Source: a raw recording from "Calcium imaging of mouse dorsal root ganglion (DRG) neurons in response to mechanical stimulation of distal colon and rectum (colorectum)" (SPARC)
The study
The authors image calcium in mouse dorsal root ganglion (DRG) neurons while stimulating the attached colorectum mechanically (distension, mucosal shear) and then chemically, to characterise colorectal afferents and locate them among thoracolumbar and lumbosacral ganglia.

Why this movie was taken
It is one of many routine recordings, collected by ganglion, focal layer (probably 'lyr' in the name) and stimulus; nobody chose it for what it shows. Live ex vivo L1 ganglion, female mouse, 14.8 weeks, saline group. VGLUT2 sensory neurons express GCaMP6f (brighter when calcium rises); widefield. The stimulus, read from the file name, is fluid flow along the colorectal lining; its onset is not recorded. Only a small share of the neurons serve the colon. Top: fluorescence as deposited, reduced in size. Bottom: same field, aligned, showing each spot's rise over baseline relative to its surroundings (black none, white 4%), lightly smoothed in space and time. It hides field-wide changes; focus shifts, movement or debris can light it up, and rings or crescents are probably dust. 175 frames, 0 to 34.8 s, one in 12 of 2100 kept, so brief events can be missed; the record's frame rate does not fit this file. Scale not recorded.

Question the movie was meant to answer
Do any neurons in this ganglion change their calcium signal during mucosal shear, and if so which and when?

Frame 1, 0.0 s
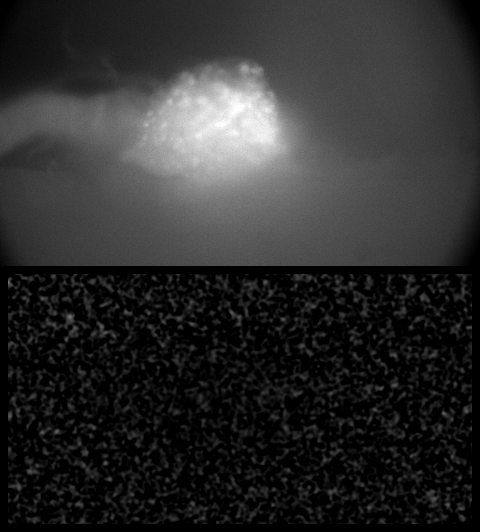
The L1 dorsal root ganglion is a packed cluster of sensory cell bodies, here still joined to a nerve or root that leaves from one side. Each pseudounipolar neuron sends one axon branch to the periphery and another toward the spinal cord. In afferents that supply the colorectum, flow over the lining would deform the endings, probably open mechanosensitive channels and trigger spikes. Where those spikes invade the soma, voltage-gated calcium channels open and GCaMP6f brightens, typically rising within a fraction of a second and decaying over about a second or longer. The experiment asks whether mucosal shear does this in any L1 neuron. Since few of them serve the colon, and shear may excite only some of those, one or no responders would be plausible.

At this moment no neuron stands out as active. Round somata are visible along the ganglion's margin, while the centre blurs into a haze of overlapping cells and out-of-focus light. Their brightness reflects GCaMP6f amount and depth as well as resting calcium, so a bright cell is not necessarily firing. The rise map shows only fine noise across the ganglion; its one slightly stronger spot lies outside, near a loose strand above the nerve, so it is probably strand movement.

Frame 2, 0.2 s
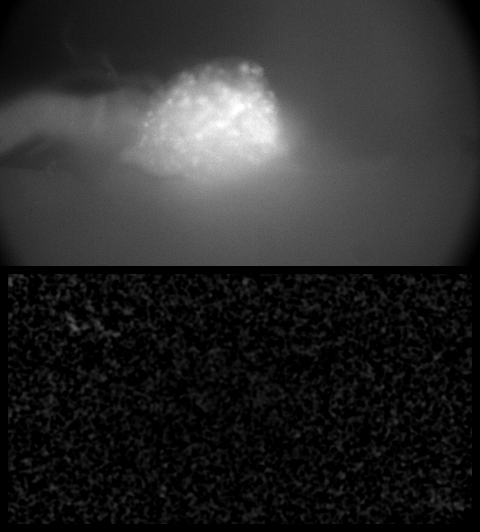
The L1 neurons stay quiet over this fifth of a second: no soma, either among the distinct cells at the ganglion's margin or in the blurred centre, rises above the fine noise of the map. GCaMP6f would already be climbing if a neuron had begun a strong burst, so most likely no cell in focus has done so. A lone spike, or a response in a deep cell buried in out-of-focus light, could still go unseen. Because the onset of flow is not recorded, this silence may simply precede the stimulus.

The only organised signal lies outside the ganglion, where the earlier spot above the nerve has become short, slanting streaks along the loose strands. That elongated shape, with no cell bodies there, supports the earlier reading that the strands, probably connective tissue or stray fibres, are shifting in the bath rather than signalling calcium.

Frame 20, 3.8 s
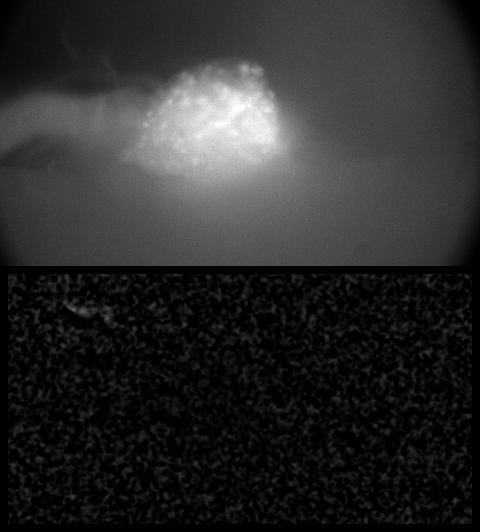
The L1 neurons remain quiet for another three and a half seconds: no cell-sized spot rises and persists anywhere in the ganglion. A sustained burst in an in-focus soma should have built up calcium and left GCaMP6f bright across several of these frames, because the indicator decays slowly. So either no colonic afferent in this layer is firing strongly, or flow has not begun; the silence cannot separate the two. Isolated spikes, deep cells or a slow rise shared by the whole ganglion could still be missed.

Only the loose strands above the nerve change much. They lean slightly toward the nerve, and their streaks wax and wane there until they join into a band at about 3.4 s, with a dark flank on the side away from the nerve. Between 3.6 and 3.8 s the pattern flips: the bright band now lies on the side away from the nerve and the dark band on the near side. Gain beside loss is what displacement produces, so this strengthens the movement reading: the strands have probably swung sharply away from the nerve. Bath currents or a jolt could do this, and it does not by itself mark stimulus onset.

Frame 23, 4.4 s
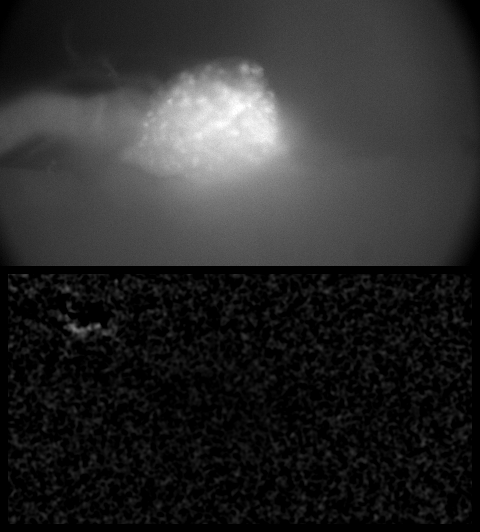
The L1 neurons still give no sign of firing: through 4.4 s no soma-sized spot builds up in the ganglion. The nerve beside it also shows no organised rise, although spikes in its axons would probably add too little calcium to show at this resolution.

The loose strands, by contrast, reverse direction. Their bright band on the side away from the nerve strengthens until 4.0 s. By 4.2 s the stronger band lies on the nerve side, and at 4.4 s it remains there with a dark gap where the strands had been. They have probably swung back past their resting position, as a flexible, tethered fibre would in moving fluid. A GCaMP6f signal would fade in place rather than switch sides within about 0.2 s, so this makes calcium an unlikely cause. The swing could come from bath flow or from tugging on the attached tissue, possibly as the stimulus starts, but the frames cannot tell these apart. Whatever moved the strands has not visibly excited a neuron in focus.

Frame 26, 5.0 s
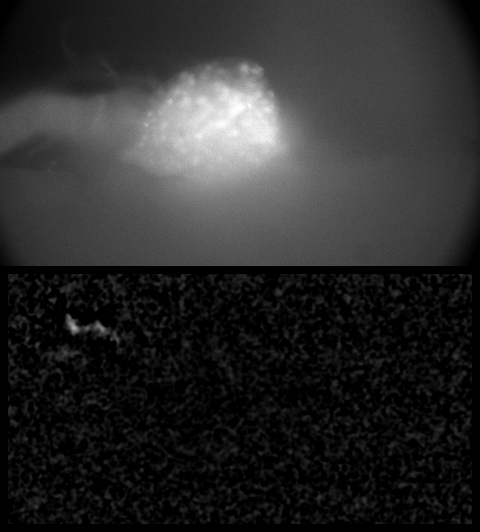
The L1 neurons still show no response: between 4.4 and 5.0 s no soma-sized rise builds and holds in the ganglion, so this layer offers no sign yet of a colonic afferent driven hard enough to load its soma with calcium.

The loose strands keep swinging. Their band on the nerve side breaks up by 4.6 s into patches farther from the nerve, returns faintly at 4.8 s, and is strong again at 5.0 s with dark gaps beside it. This return within about 0.6 s argues against the single jolt considered earlier and suggests a continuing push, probably from bath perfusion or repeated tugging through the tissue; the sparse sampling leaves its true rhythm unknown. The nerve's neighbouring edge is faintly dark at 4.6 s and faintly bright at 5.0 s, so the nerve may be rocking slightly too. Axonal calcium is a poor explanation for paired losses and gains along an edge.

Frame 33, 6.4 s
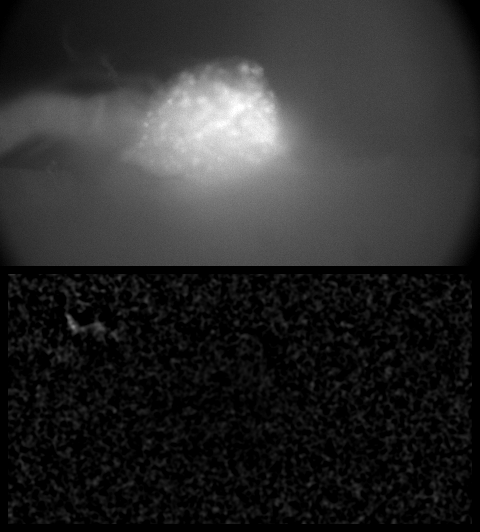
The L1 neurons stay silent through 6.4 s: no soma-sized rise builds and holds at the ganglion's margin or in its hazy centre. If flow is already running over the mucosa, it has not driven any in-focus neuron hard enough to produce a visible GCaMP6f response. As the onset is unknown, the neurons could still be at rest before the stimulus.

The loose strands now behave a little differently. Their band on the nerve side fades by 5.4 s, recovers by 6.0 to 6.2 s and weakens slightly at 6.4 s, without crossing to the other side. Fading and returning in place could by itself pass for calcium, but the dark flank and the earlier reversals still favour movement. The strands are probably held toward the nerve and making smaller excursions. A faint patch at the nerve's near edge roughly follows them, lost at 5.4 s and back by 6.0 s, as if a shared push moves both.

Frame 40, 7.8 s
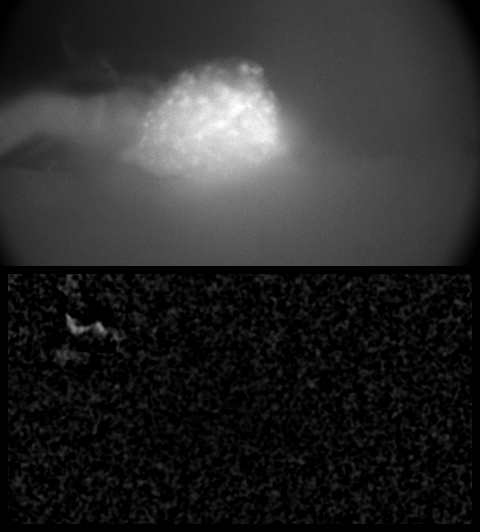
The L1 neurons remain quiet to 7.8 s: no cell-sized rise builds in the ganglion, even while movement beside it grows. This matters for the experiment, because whatever is pushing on the tissue near the nerve has not produced a visible GCaMP6f response in any in-focus soma. It still does not show whether shear has begun at the colorectum.

The loose strands dim slightly by 6.8 to 7.2 s, then brighten from 7.4 to 7.8 s into a continuous band with a dark flank on the side away from the nerve. They have probably moved further toward the nerve again. A diffuse patch at the nerve's near edge appears faintly at 7.2 s and strengthens alongside them, which supports a shared push, from bath flow or traction, that also shifts the nerve or its sheath. Axonal calcium cannot be excluded for that patch alone, but its confinement to the edge and its timing with the strands make it less likely.

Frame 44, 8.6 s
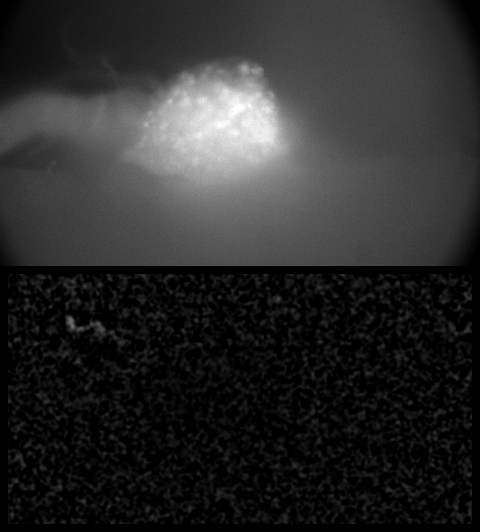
The L1 neurons stay quiet through 8.6 s, with no cell-sized GCaMP6f rise in the ganglion as the movement beside it subsides. Neither the build-up of that movement nor its easing is matched by visible calcium entry in an in-focus soma, so there is still no sign of a shear-driven afferent or of when flow begins.

The nerve's near edge settles first: its diffuse patch is still clear at 8.0 s, fainter at 8.2 s and almost gone by 8.4 s. The loose strands hold their position toward the nerve until 8.4 s, then their band weakens and its dark flank shrinks at 8.6 s, so they are probably easing back. This staggered release qualifies the close timing noted at 7.8 s. A shared push remains plausible if the tethered strands and the stiffer nerve recoil differently, but the patch's fading in place cannot by itself exclude axonal calcium.

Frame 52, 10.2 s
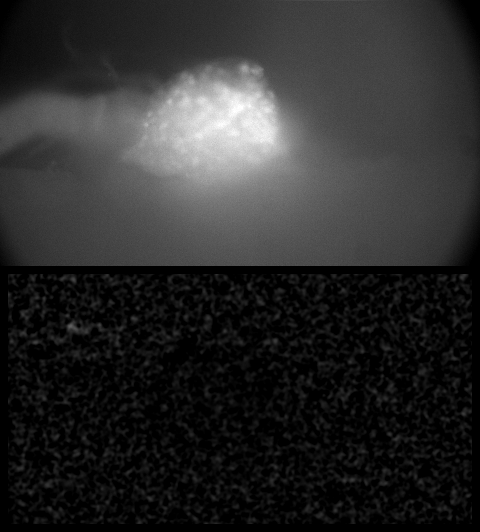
The L1 neurons stay quiet through 10.2 s: no soma-sized GCaMP6f rise builds and holds, so there is still no sign of a shear-driven afferent in this layer. Instead a small patch of lost light, a little under 1% deep, slides along the ganglion's margin toward the nerve, starting at about 9.2 s and still moving at 10.2 s. Calcium falling in a neuron would stay in that neuron, and a tilt of the tissue would not travel, so this is probably the shadow of a cell or scrap of debris drifting past in the bath.

The loose strands did not simply ease back after 8.6 s; they resumed rocking. Their band breaks up at 8.8 s, returns at 9.2 s with its dark flank, weakens by 9.4 to 9.6 s, peaks again at 10.0 s and fades by 10.2 s. A faint patch near the nerve's edge reappears at both peaks, restoring some support for a shared push. The drifting shadow suggests that fluid is moving beside the ganglion, so bath flow becomes a more plausible source, though traction from the attached gut is not excluded and sampling is too sparse to give the rhythm.

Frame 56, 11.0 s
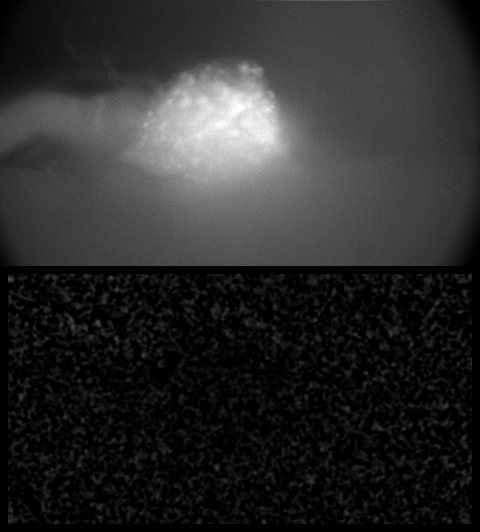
The L1 neurons are still at rest through 11.0 s: no soma along the ganglion's margin or in its centre gains GCaMP6f signal that builds and holds. The map's flicker is weaker over the bright ganglion than over the surrounding bath, so a strong burst in a focused soma should stand out there. The silence therefore probably reflects neurons that are not firing strongly, though deep cells, single spikes or flow that has not yet begun remain possible.

The patch of lost light keeps travelling along the ganglion's margin toward the nerve, pausing at about 10.2 to 10.6 s and moving on by 10.8 s. Each stretch of margin recovers after it passes, which supports a drifting shadow over lasting tilt or calcium loss.

The loose strands have mostly settled. Their band is gone by 10.4 s, and only small, faint slanting streaks return by 10.8 to 11.0 s, without the earlier strong dark flank, so whatever rocks them is probably pushing less.

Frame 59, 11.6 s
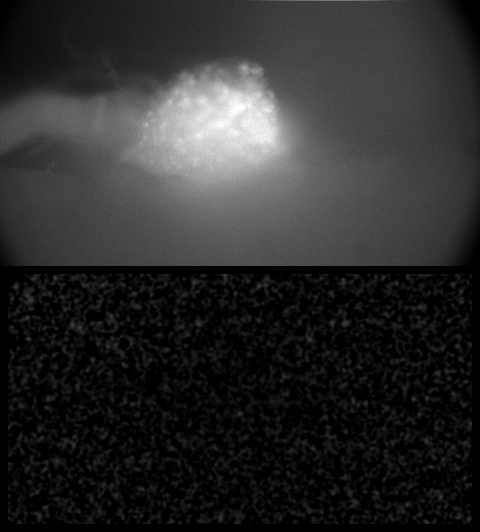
The L1 neurons remain at rest through 11.6 s, as no soma at the ganglion's margin or in its centre gains a GCaMP6f signal that builds and holds. The recording still gives no evidence of a shear-driven afferent in this layer, and the silence still cannot tell unresponsive neurons from neurons not yet stimulated.

The travelling patch of lost light weakens as it nears the junction of ganglion and nerve, and by 11.6 s only a faint trace lies further along the margin. In about 2.4 s it has skirted much of that side of the ganglion without leaving any cell dimmer, as a particle carried by slow fluid movement would.

The loose strands make one more small excursion. Their slanting streaks join into a short, faint band at 11.2 s, shrink by 11.4 s and nearly vanish by 11.6 s. This is weaker than the swings before 10.2 s, so whatever rocks them has probably eased rather than stopped. The nerve's edge brightens faintly in step, which gives slight support to a shared push.

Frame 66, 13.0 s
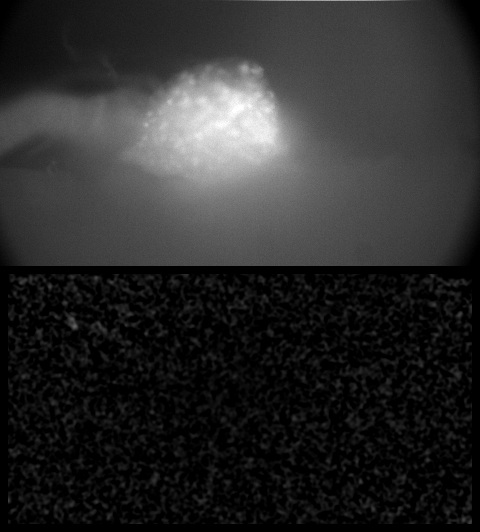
The L1 neurons stay at rest through 13.0 s: no soma-sized GCaMP6f rise builds and holds, either at the ganglion's margin or in its crowded centre. The known decay of the indicator, around a second or longer, should carry a strong burst across several of these frames, so a vigorous response in a focused neuron is unlikely. A few spikes in a colonic afferent could still leave too little calcium to see, and flow may not have begun.

The loose strands are nearly still from 11.8 to 12.0 s, then stir again. A short band appears at 12.2 s with a dark flank on the side away from the nerve, so they have probably leaned toward the nerve once more. It weakens by 12.6 to 12.8 s and returns as a compact patch at 13.0 s, with a fainter one closer to the ganglion. This supports the view that the push had eased rather than stopped. The nerve's edge changes too little to read.

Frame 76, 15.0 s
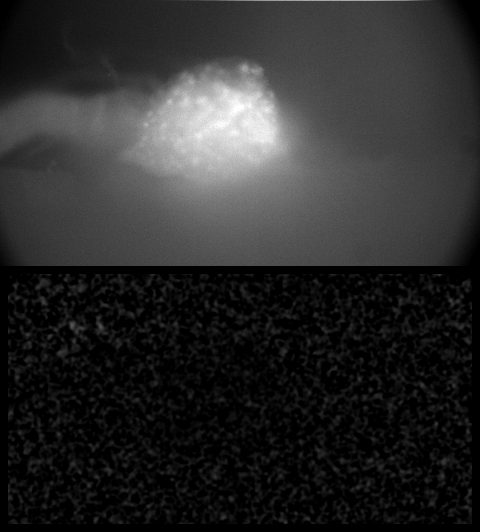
The L1 neurons stay at rest through 15.0 s: no soma at the ganglion's margin or in its centre gains a GCaMP6f signal that builds and holds. With the recording over two-fifths done, either no focused colonic afferent in this layer is being driven strongly or flow has not begun.

The loose strands make their clearest excursion since about 10 s. The patches seen at 13.0 s join by 13.4 s into a kinked band along the strands toward the ganglion, which holds to 14.0 s, is almost gone by 14.4 s and leaves small patches at 15.0 s. A dark flank on the side away from the nerve accompanies the band, so the strands have again leaned toward the nerve, and the push is probably intermittent rather than steadily dying away. The nerve's edge is faintly brighter from 13.2 to 14.2 s and falls back as the band goes, which modestly supports the nerve or its sheath moving with the strands.

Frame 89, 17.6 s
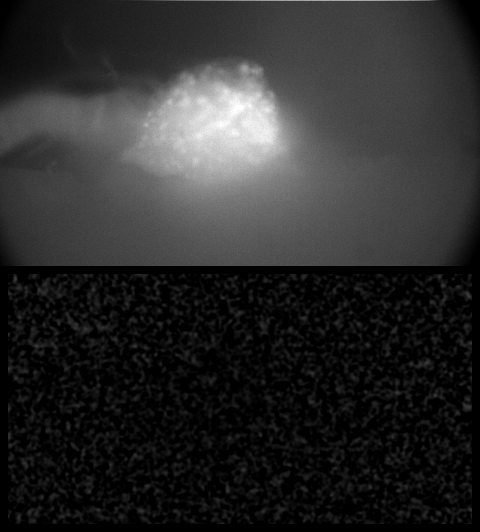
The L1 neurons remain at rest through 17.6 s, halfway through the recording: no soma at the ganglion's margin or in its centre gains a GCaMP6f signal that builds and holds. If flow has been running for any length of time, the focused cells in this layer are either not colonic afferents or are too weakly driven by shear to load their somata with visible calcium. If it has not started, this is simply their resting state. A sparse discharge of single spikes would fit either case.

The loose strands are calmer too. Only small patches linger on them to 16.8 s, spread into a faint short line by 17.2 s and sink almost into the flicker by 17.6 s, with no dark flank and no matching change at the nerve's edge. The push on the tissue is therefore probably weak now, though earlier lulls were followed by fresh excursions.

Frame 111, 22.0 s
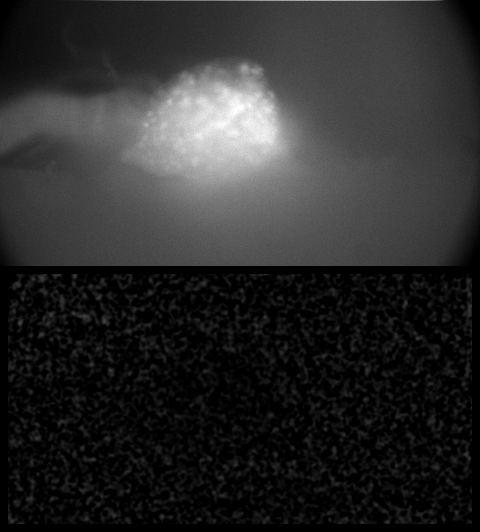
The L1 neurons stay at rest through 22.0 s: no soma at the ganglion's margin or in its centre gains a GCaMP6f signal above the flicker. In earlier nerve recordings from mice, mucosal afferents were much scarcer in the splanchnic pathway, which enters the cord through thoracolumbar ganglia such as L1, than in the pelvic pathway through the lumbosacral ganglia: about 4% against 25% of mechanosensitive afferents [PMC6288476]. A layer of L1 without a shear-responsive cell would fit that pattern, but with flow onset unknown and deep cells blurred, this recording alone cannot establish it.

The loose strands are slowly changing position. From about 18 s the faint signal leaves the nerve side and small patches appear on the side away from the nerve, sometimes above a weak dark gap, as at 22.0 s. They have probably drifted through the middle of their range, where displacement shows least, so the faintness does not mean that the push has stopped. Whether the gut is being stimulated now remains unreadable from here.

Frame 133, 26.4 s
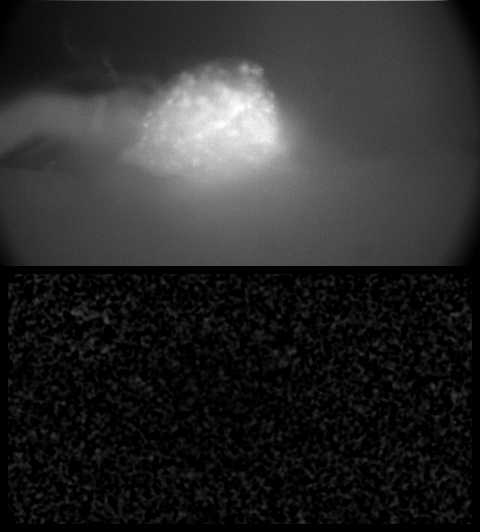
The L1 neurons still show no clear response through 26.4 s. A faint, diffuse patch appears at 26.2 to 26.4 s on or just outside the ganglion's margin on the side away from the nerve. It is barely above the flicker, lacks the round outline of a soma and coincides with a jolt of the preparation, so a slight shift of that bright edge explains it at least as well as calcium entry. It counts as a response only if it holds its place and then decays as GCaMP6f does.

The loose strands drift further from the nerve, carrying a faint line from about 23.6 s, and then swing sharply. At 25.6 and 25.8 s the ganglion dips and then brightens by about 0.3% as a whole, too fast to be GCaMP6f. By 26.2 s a bright band lies on the strands' far side with a dark flank toward the nerve, and by 26.4 s it has already weakened. This resembles the swing near 4 s and is probably a second jolt, perhaps from a change in flow or traction, but nothing in the frames says whether the stimulus caused it.

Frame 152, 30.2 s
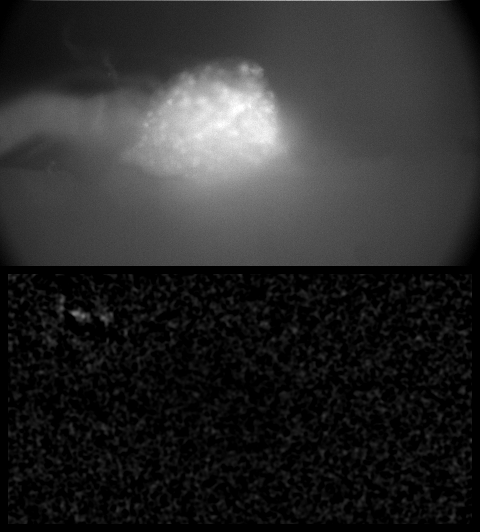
The L1 neurons remain at rest through 30.2 s. The faint patch at the ganglion's far margin has sunk back into the flicker by 27.0 s. A burst strong enough to load a soma with calcium should normally have decayed more gradually, so this was probably noise or a slight edge shift during the jolt. No other soma builds and holds a GCaMP6f rise.

The loose strands complete their sharp swing: at 26.6 s the far band is gone and a diffuse signal lies on the nerve side and at the nerve's edge, then the far side is brighter again from 26.8 s. After that they stay displaced away from the nerve, opposite to their position around 7.8 s, with a dark flank on the nerve side. Their patches strengthen to 27.6 s, weaken by 28.4 s, return at 29.0 s, dip at 29.6 s and are strong again at 30.2 s, a rocking no larger than before the jolt. Bath flow or traction could do this, but even if it accompanies mucosal shear, no focused neuron visibly responds.

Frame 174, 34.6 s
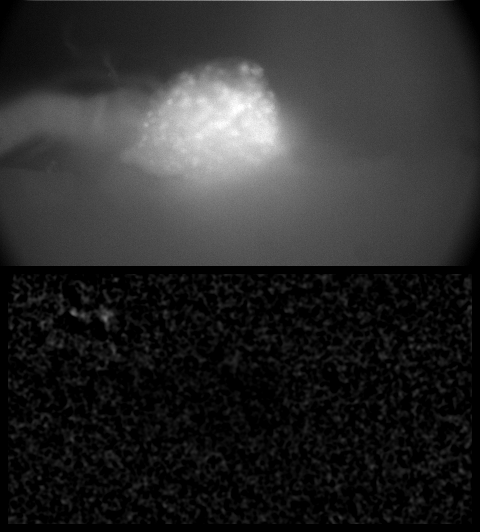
The L1 neurons stay at rest to 34.6 s, almost the end of the recording: no soma at the ganglion's margin or in its centre builds and holds a GCaMP6f rise. The movie's answer is therefore that no focused neuron in this layer visibly responds. If shear was applied, these cells probably either do not serve the stimulated colon or fire too sparsely to load their somata with detectable calcium. Without a recorded onset, this cannot prove insensitivity, and deep cells, isolated spikes or a rise shared by the whole ganglion would be missed.

The loose strands keep rocking, easing from 31.6 s to a minimum near 33.2 s. By 33.8 s their patches and the dark flank on the nerve side are strong again, and both remain at 34.6 s, consistent with renewed displacement away from the nerve. A faint, diffuse rise toward the nerve accompanies this, weakly reviving the idea of a shared push. That movement, at whatever strength, was never matched by a visible neuronal response.

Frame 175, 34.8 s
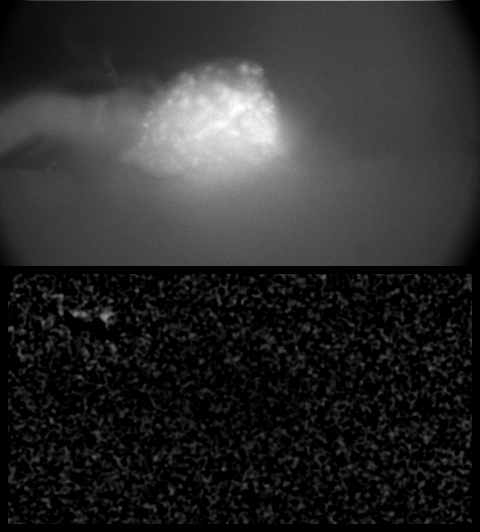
The L1 neurons end the recording at rest: in this last fifth of a second no soma at the ganglion's margin or in its centre gains GCaMP6f signal above the flicker. The conclusion at 34.6 s stands, though a response beginning just as the recording stops would not have had time to build.

The loose strands stay displaced away from the nerve, with two patches on the far side and one dark band on the nerve side, much as at 33.8 s. A faint bent line farther along, away from the ganglion, was already present at 32.8 and 33.8 s, so it is probably more of the same strand held out of place. The rise map is noisier in this final frame than in those before it, so small differences from 34.6 s, including the break-up of the diffuse rise toward the nerve, say nothing reliable about the tissue.

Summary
L1 sensory neurons carry signals from body tissues, including the colorectum, to the spinal cord. In colonic afferents tuned to flow, shear should deform the endings and trigger spikes. Where spikes invade the soma, calcium enters and GCaMP6f brightens. From 0 to 34.8 s, no focused soma built and held such a rise. A faint patch at the ganglion's far margin at 26.4 s had faded by 27.0 s and was probably noise or an edge shift. From 9.2 to 11.6 s a small patch of lost light travelled along the margin toward the nerve, probably the shadow of something drifting in the bath.

The only sustained change was outside the ganglion, in loose strands beside the nerve, probably connective tissue or stray fibres. They leaned toward the nerve early, drifted through the middle of their range at about 18 s and leaned away from it later. Two sharp swings broke this drift, at 3.8 to 5.0 s and 26.2 to 26.8 s. Paired gains and losses indicate movement, probably from bath flow or traction, rather than calcium.

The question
No neuron in this layer visibly changed its calcium signal, so there is no responder to name or time. The movie answers only partly. It argues against strong, lasting responses in focused cells: an inserted soma-sized rise of 2% over its surroundings, decaying over a second, was recovered almost every time, though one of 1% usually was not. Earlier work on lumbosacral ganglia counted a rise of 3% within 200 ms as a transient [PMC6513768]. It cannot show that these neurons are insensitive to shear. Flow onset is unknown, one frame in 12 was kept, deep cells are blurred, and the map hides field-wide changes. Sparse spikes could leave too little calcium to see, and there may be few or no colonic afferents in this layer.

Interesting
1. The focused neurons show no visible spontaneous activity. This could reflect a quiet, uninjured ganglion, as mucosal afferents are generally silent at rest [PMC6288476], or cells that cannot report firing. I am fairly sure of the silence, not of its cause. Stimulating the nerve electrically, then adding high potassium, would test axonal conduction and GCaMP6f function separately.

2. The strands jolt sharply twice, near 4 and 26 s, and around each time the whole ganglion flickers in brightness by about 0.3%. Shear recordings from the other two layers of this ganglion also jolt early, near 3 and 5 s, and one again near 30 s. I am confident of the jolts. They could mark flow switching on and off, which is a guess. Recording the valve commands with the images, and repeating with the valves run but the colon disconnected, would test it. If it is right, this layer stayed silent through about 22 s of flow.

3. The strands' change of side between early and late is mostly a slow drift. It could come from settling of the tissue or a steady change in bath level or traction. I am confident of the drift, not of its cause. Recording for the same time with no stimulus would show whether it happens anyway.

